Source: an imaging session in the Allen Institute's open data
# In a still mouse, the inhibitory cells of visual cortex answer the end of a grating more than its start

This mouse was learning to report changes in a flashing grating, and it spent most of the hour sitting still. While it sat, only 12% of the inhibitory neurons in its upper visual cortex rose during each repeat of a grating, and none of those nearest the surface. What moved nearly all of them was the grating's disappearance. About 210 ms after each flash ended, nine cells in ten dipped together and then rebounded on a blank screen.

A few times the mouse abruptly broke into a run, and the same cells behaved like a different circuit. Three quarters now rose with each flash, and the rebound was gone. The population also surged, then faded over a minute although the running went on, while a small group of cells in the upper 200 µm slowly shut down.

## The circuit and the experiment

Inhibitory neurons control when, and in which part of the cell, cortical pyramidal neurons can be excited. From other work, parvalbumin cells inhibit cell bodies and follow sensory input quickly. Somatostatin cells inhibit dendrites, and VIP cells mainly inhibit other inhibitory cells. Neurogliaform cells and their relatives, common in layer 1, supply slow inhibition to the tips of the dendrites.

In this young adult male, a genetic driver for inhibitory neurons put the calcium indicator jGCaMP8s into all these classes without distinguishing them. Every cell-type name used below is therefore a guess. A two-photon microscope followed eight planes of primary visual cortex, each 400 µm wide, at depths of 40 to 300 µm, about 9.5 times a second. Finer timings come from pooling many flashes. The account rests on 496 cell bodies away from the drifting image borders: 127 superficial (40–85 µm, roughly layer 1 and its border), 175 intermediate (115–200 µm) and 194 deep (240–300 µm, roughly lower layer 2/3). Activity is given as ΔF/F, the change in a cell's fluorescence as a percentage of its baseline, and ± marks a standard error.

The task was an early stage of change-detection training. One of four static gratings, two of each orientation, appeared for 250 ms every 750 ms, 4,804 times in all. Now and then it turned by 90 degrees, and a prompt lick earned water.

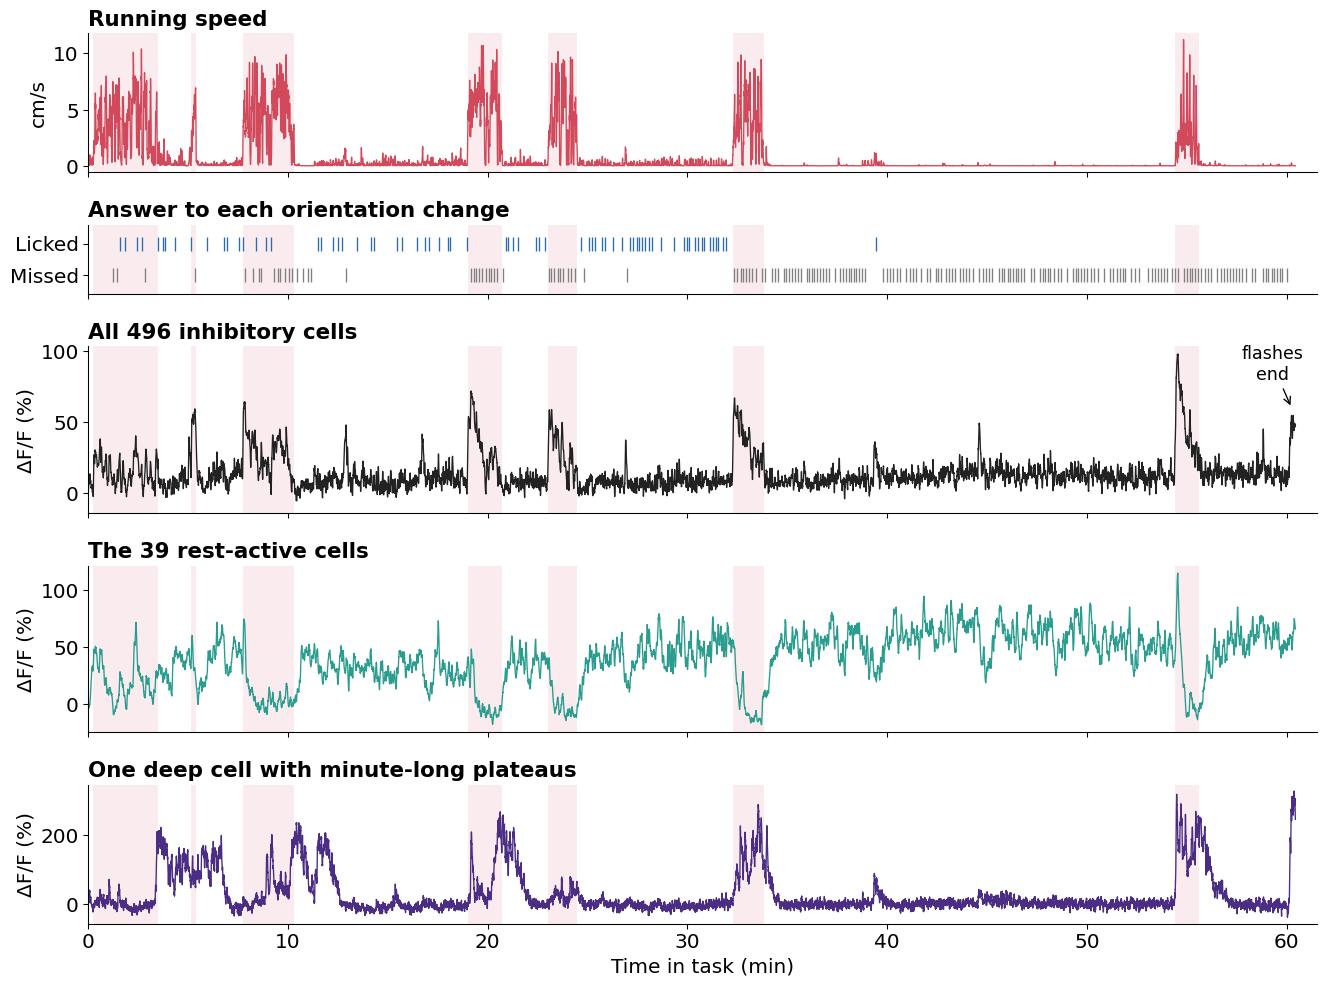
*The whole hour. Shading marks the seven running bouts.*

The mouse understood the task. When still during the first 32 minutes, it caught 64 of 72 changes and licked after about 19% of comparable repeats. Running mostly took it off the task: it caught 5 of 8 changes in its opening bout but only 3 of 33 in the next four. Three of those four began just after a reward, which the mouse abandoned after two or three licks instead of the usual fifteen. They look more like agitation than exercise. After minute 32 it quit, answering 1 of 152 changes and only 4 of 15 free drops of water.

## 1. The end of a flash sets off a shared dip and rebound

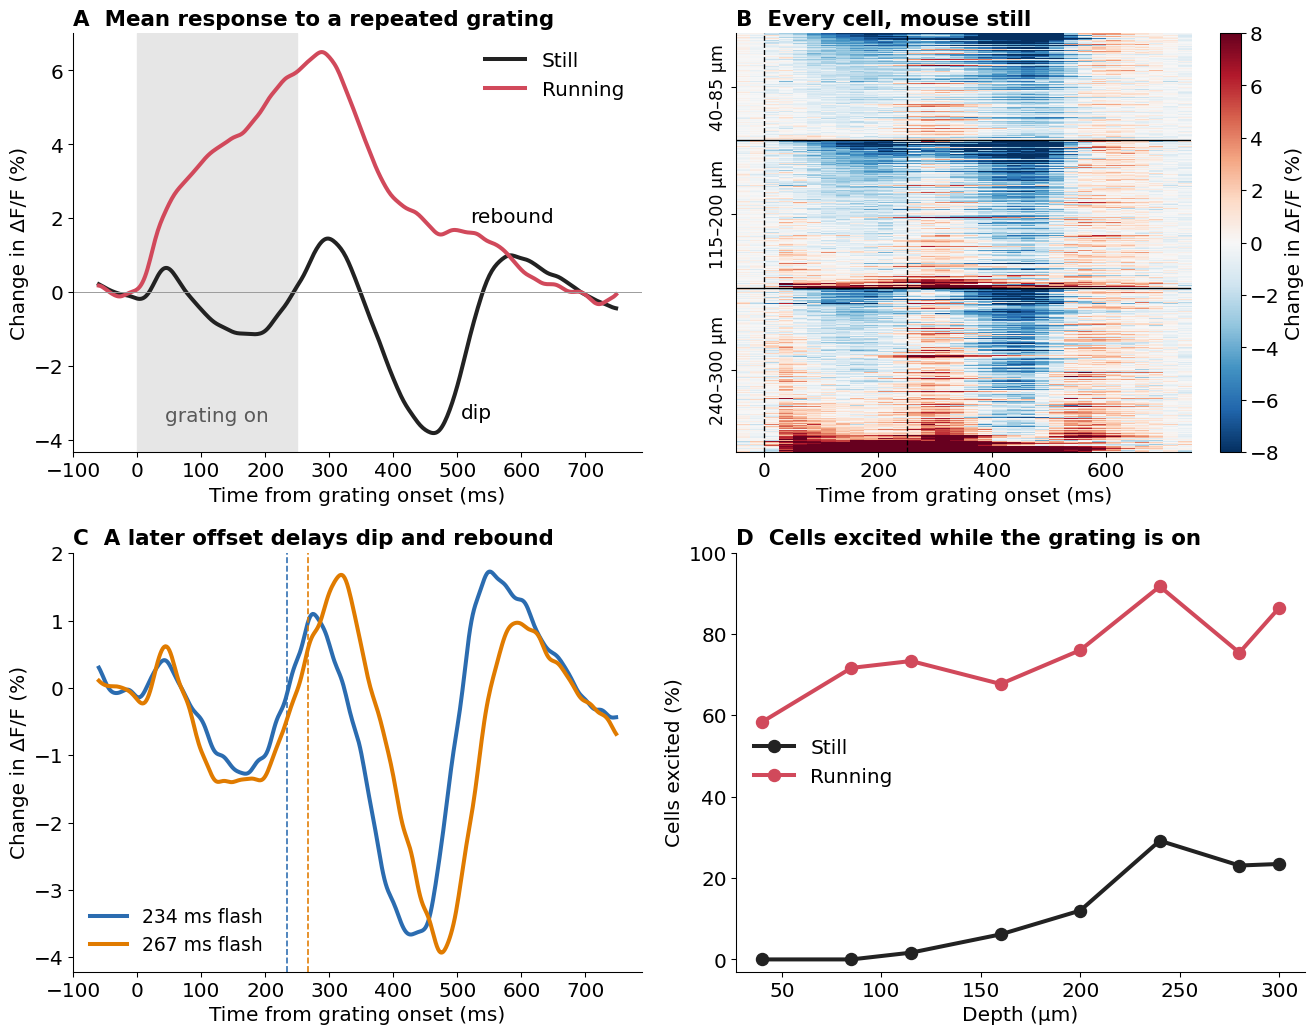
*Responses to repeated gratings, relative to the moment before each flash. Dashed lines mark onset and offset in B, and the two offsets in C.*

In the still mouse each flash produced three beats. A small peak came about 45 ms after onset, mainly in deep cells. A second came about 50 ms after offset. The population then fell to a trough 210 ms after offset and rebounded to a third peak at about 335 ms. The trough lay 3.7% ΔF/F below the level before the flash, making it the largest deflection of the cycle.

The dip was significant in 88% of cells and the rebound in 90%. The dip was also dependable, appearing in the population average on 94% of 2,499 single flashes.

An accident of the display shows what triggers it. Some flashes lasted 234 ms and others 267 ms. The extra 33 ms left the onset peak in place but delayed the fall into the dip by 40 ms and the climb out of it by 34 ms. The sequence is thus timed from the grating's disappearance.

The surrounding mesh of inhibitory axons and dendrites, the neuropil, dipped too. But 74% of cell bodies kept a significant dip after that background was subtracted in full, and the wheel showed no movement at that moment. The dip persisted after the mouse quit, though the rebound then peaked 30–40 ms later.

The spacing of the last two peaks corresponds to about 3.5 Hz. Mouse visual cortex is known to produce visually evoked 3–5 Hz oscillations that reduce its responsiveness (Einstein and colleagues, 2017). This rhythm has been tied to the loop between thalamus and cortex (Nestvogel and McCormick, 2022), though its origin is debated. The likeliest reading is that each offset launches one cycle of it. Because nearly all inhibitory cells fall together, the dip probably reflects a brief withdrawal of excitation from the whole network, and not one inhibitory class silencing another. Neither the thalamus nor the pyramidal cells were recorded, so this remains an inference.

## 2. Running makes most cells rise with each flash

While a repeated grating was on the screen in the still mouse, 12% of cells rose and 62% fell. During running, 75% rose and 1% fell. In all, 224 cells (45%) switched from a significant fall to a significant rise, and none switched the other way. The three beats merged into a single climb that lasted through the flash, and the rebound was absent in all seven bouts.

Depth mattered most at rest. The flash then raised none of the superficial cells, 6% of the intermediate cells and 25% of the deep ones. During running the figures were 65%, 72% and 84%.

The fall at rest need not mean that the grating suppressed the cells. Most were already sliding down from the previous rebound, and that slide could account for about 70% of their fall. The running response is widely shared with the neuropil: with that background fully subtracted, 40% of cells rose during running, against 12% at rest.

Thirteen cells, all at 200 µm or deeper, went against the trend. At rest they rose within about 50 ms to every grating, by an average of 17% ΔF/F. The rise shrank in eleven of them during running, and the average to 10%, largely because they stayed more active between flashes. Their speed, depth and broad tuning would suit parvalbumin basket cells.

Tuning lay mostly in each cell's sustained level, which carried over from one flash to the next. At rest, 43% of cells distinguished the two orientations in this way, typically by 4–5% ΔF/F. These levels identified which of the four gratings was shown on about 90% of held-out flashes, whether the mouse sat or ran, against about 30% by chance. They still did so 81% of the time at the end of the blank, perhaps only because calcium clears slowly. What running sharpened was the step from blank to flash, which alone identified 72% of running flashes and 44% of still ones.

Running is known to raise the activity of parvalbumin, somatostatin and VIP cells during visual stimulation (Pakan and colleagues, 2016). Here it probably moves thalamus and cortex out of their rhythmic mode. A grating could then sustain local excitation for its whole duration and carry the inhibitory cells along.

## 3. The running surge fades, and it fades from the surface down

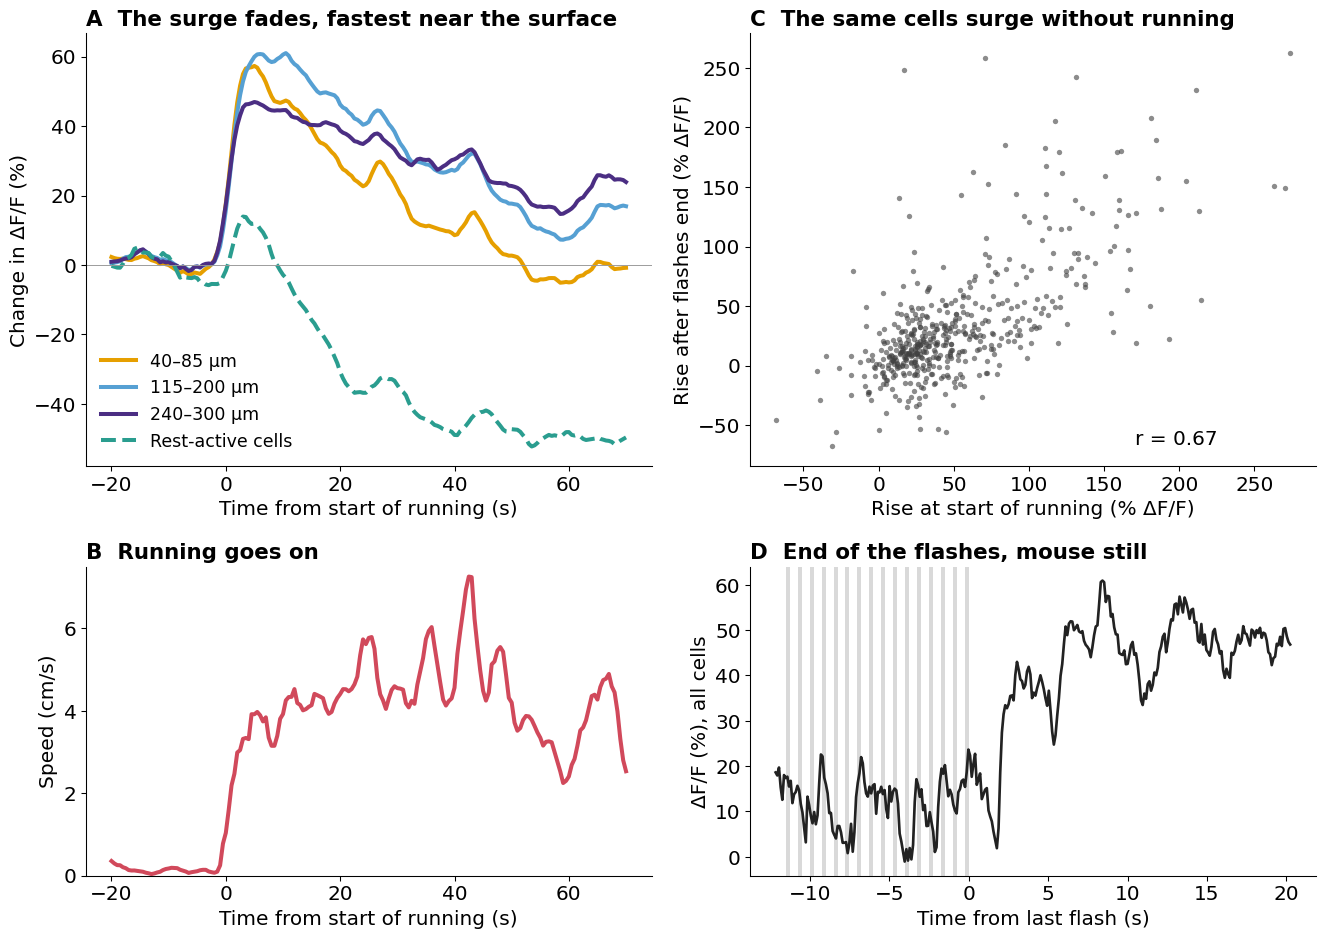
*A and B average five long running bouts, pauses included. In C each dot is a cell. Grey bars in D are the last flashes of the session.*

Five bouts began abruptly from rest and lasted 71 to 155 seconds. In their first 2–12 seconds the population rose by 52% ΔF/F, against 22% in the gentler opening bout. Of all cells, 83% rose in all five. The surge then halved by about 30 seconds. At 50–70 seconds only 16% ΔF/F remained, counting just the moments when the mouse was actually running. By then it paused about a third of the time, but between pauses it had not slowed: its speed was 5 cm/s early and 6 cm/s late.

The surge started at a similar size at every depth but lasted very differently. After a minute, superficial cells retained 3% of their initial rise, intermediate cells 29% and deep cells 54%. Without the cells that shut down during running, described below, the figures were 16%, 35% and 52%. Either way, the order held in all five bouts.

Persistence was a stable trait of each cell, with a rank correlation of 0.91 between separate sets of bouts. Yet neighbours within 40 µm were no more alike in it than distant cells in the same plane. This argues against a local optical cause, such as a swelling blood vessel. The visual response, meanwhile, faded much less, from 5.0% to 3.8% ΔF/F.

In other work, noradrenaline axons in cortex become active as walking starts and then decay, whereas acetylcholine axons stay active throughout (Reimer and colleagues, 2016). One guess is that superficial cells follow a transient signal of the first kind, and deep cells a sustained one. Adaptation within the cells could produce the same picture. In either case, the balance of inhibitory activity moves deeper as a run goes on.

## 4. The surge does not need running

Seven smaller surges, of 19–34% ΔF/F, occurred outside the runs. In five the mouse fidgeted, rocking the wheel, and in two it gave only a twitch. They recruited much the same cells as a running onset, with correlations across cells of 0.55 to 0.85.

The clearest case came when the flashes stopped for good. The first missing flash drew no rise from the population. Then, two seconds after the last grating, activity jumped. It averaged 46% ΔF/F, up from 12%, and was still high when the recording ended 20 seconds after that grating. The wheel gave a tiny twitch, but the mouse never ran. The pattern across cells again resembled running onset (correlation 0.67).

This happened once, and a sound or movement of the apparatus at the end of the task cannot be excluded. Its delay and abruptness suggest an animal being roused more than a visual response to a missing stimulus. The surge is probably an alerting signal that often accompanies the start of running, although no pupil measurement was available to confirm this.

Within the seven smaller surges, the visual response was only 0.7 ± 0.7% ΔF/F on 30 flashes when the wheel was still. On 25 flashes when it rocked, the response was 3.6%, close to the 4.0% seen during running. On this thin evidence, the rise to each flash follows movement more closely than it follows the surge.

## 5. A minority in the upper 200 µm is active at rest and shuts down slowly

Thirty-nine cells, 8% of the total, stood at the opposite extreme. They were continuously active while the mouse sat, and fell by 49% ΔF/F during long runs, to about the lowest levels they ever reached. They made up 15% of superficial cells and 11% of intermediate cells, but only 1 of the 194 deep cells. Cells picked out on four bouts fell again in the fifth in 97–100% of cases. Their raw fluorescence dropped by a fifth while the neuropil around them stayed level.

These rest-active cells were strikingly slow to follow a run. In its first seconds they held steady or even rose. They took about 19 seconds to complete half of their fall, and about 15 seconds after the run to recover halfway. They also fell after five of the seven smaller surges, but not during the long surge that followed the last flash.

They were the strongest participants in the resting rhythm, with a rebound after each flash of 9.7% ΔF/F against 3.6% in other cells. Across the whole population, the larger a cell's rebound at rest, the lower its activity late in a run (rank correlation −0.48).

Bugeon and colleagues (2022), who identified recorded cells by their genes, found a similar axis. Inhibitory subtypes that favour resting, oscillatory states express more inhibitory acetylcholine receptors, and they include one subtype of putative neurogliaform cell. That subtype is a reasonable guess for the cells here. Acetylcholine might build up gradually, or the initial surge might mask an earlier suppression. On this guess, the dendritic tips of pyramidal cells lose one steady source of inhibition as a run goes on.

## 6. A change is signalled even when ignored, and the start of licking hides the dip

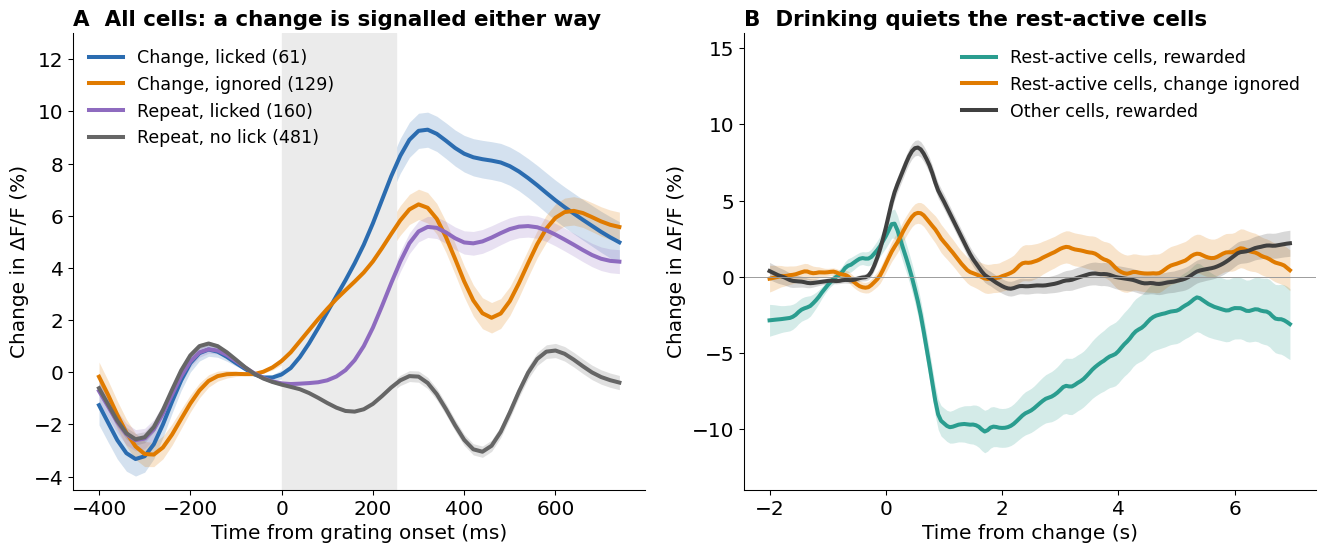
*Responses in the non-running mouse, with numbers of trials in brackets and standard errors shaded. Smoothing makes the rises appear slightly early.*

A new orientation excited the population even at rest. While the grating was on, activity exceeded that for the preceding repeat by 4.3 ± 0.6% ΔF/F on 61 changes that the mouse caught. On 129 changes that it ignored after quitting, the excess was 3.7 ± 0.4%. The two did not differ detectably, though they come from different halves of the hour and an impending lick alone added about 2%.

The ignored changes drew no licks and almost no wheel movement. They significantly excited 30% of cells and suppressed none, and the signal was similar in size at all depths. It appeared for all four gratings, and the next flash drew no extra rise. Given one held-out change and one repeat, the population picked the change 84% of the time. Much of this signal was shared with the neuropil: after full subtraction, three quarters of cells still leaned positive, but only 8% significantly.

Broadly tuned cells that pool input from many pyramidal neurons would behave this way, because each new orientation recruits inputs that have not yet adapted. The mouse evidently did not quit because its cortex had stopped registering changes.

What did separate action from inaction came later. After an ignored change the dip was intact, lying 4.7% ΔF/F below the peaks on either side. After a caught change it was absent. It also shrank from 4.1% to 0.5% when the mouse licked mistakenly at a repeat, so neither change nor reward is required. Yet steady licking left it intact, at 3.8% on 144 flashes during drinking. A burst of activity accompanies the first lick, and probably fills in the trough without stopping the rhythm.

Drinking quieted the rest-active cells within a second, and they lay 9.4% ΔF/F lower at 1–3 seconds after a rewarded change. The other cells were by then back at baseline on average. Mistaken licks lowered the rest-active cells by only 2.0%, and ignored changes not at all. Rewarded licking lasts much longer, so reward and movement cannot be separated here.

## 7. Cells resemble their own kind more than their neighbours

At rest, after allowing for the average response to the gratings, 94% of cell pairs fluctuated together. Distance hardly mattered. Within a plane, the correlation was 0.22 for cells less than 50 µm apart and 0.20 for cells more than 300 µm apart. Across 150 µm or more of depth it was still 0.19. Full neuropil subtraction lowered these values to 0.10–0.15.

Functional kind mattered far more. Rest-active cells more than 250 µm apart correlated at 0.32, and strongly surging cells that far apart at 0.38. A rest-active cell and a surging cell within 100 µm of each other correlated at only 0.06. The rest-active cells showed no clustering within their planes, and most other cells lay between the two groups, correlating moderately with both. The upper cortex thus holds an intermingled continuum whose two ends fluctuate almost independently, each probably coordinated by widespread inputs or by electrical coupling among cells of one type.

One cell at 280 µm kept its own time (first figure, bottom). Usually quiet, it entered plateaus of around 100–200% ΔF/F that lasted up to three minutes. It stayed on after four of the five long runs, when most cells had subsided. Some interneurons are known to fire persistently after prolonged excitation (Suzuki and colleagues, 2014), but calcium in a single cell can only hint at that.

## How far this reaches

These results come from one mouse on one day, and the slow effects rest on five running bouts that may have been unusually agitated. The session cannot say whether the offset rhythm is a product of training, although related rhythms are known to grow with stimulus familiarity. It does show that the same inhibitory cell can follow a flash or its ending, depending on what the animal is doing, and that the cells go on adjusting to a new behavioural state for a minute after it begins.

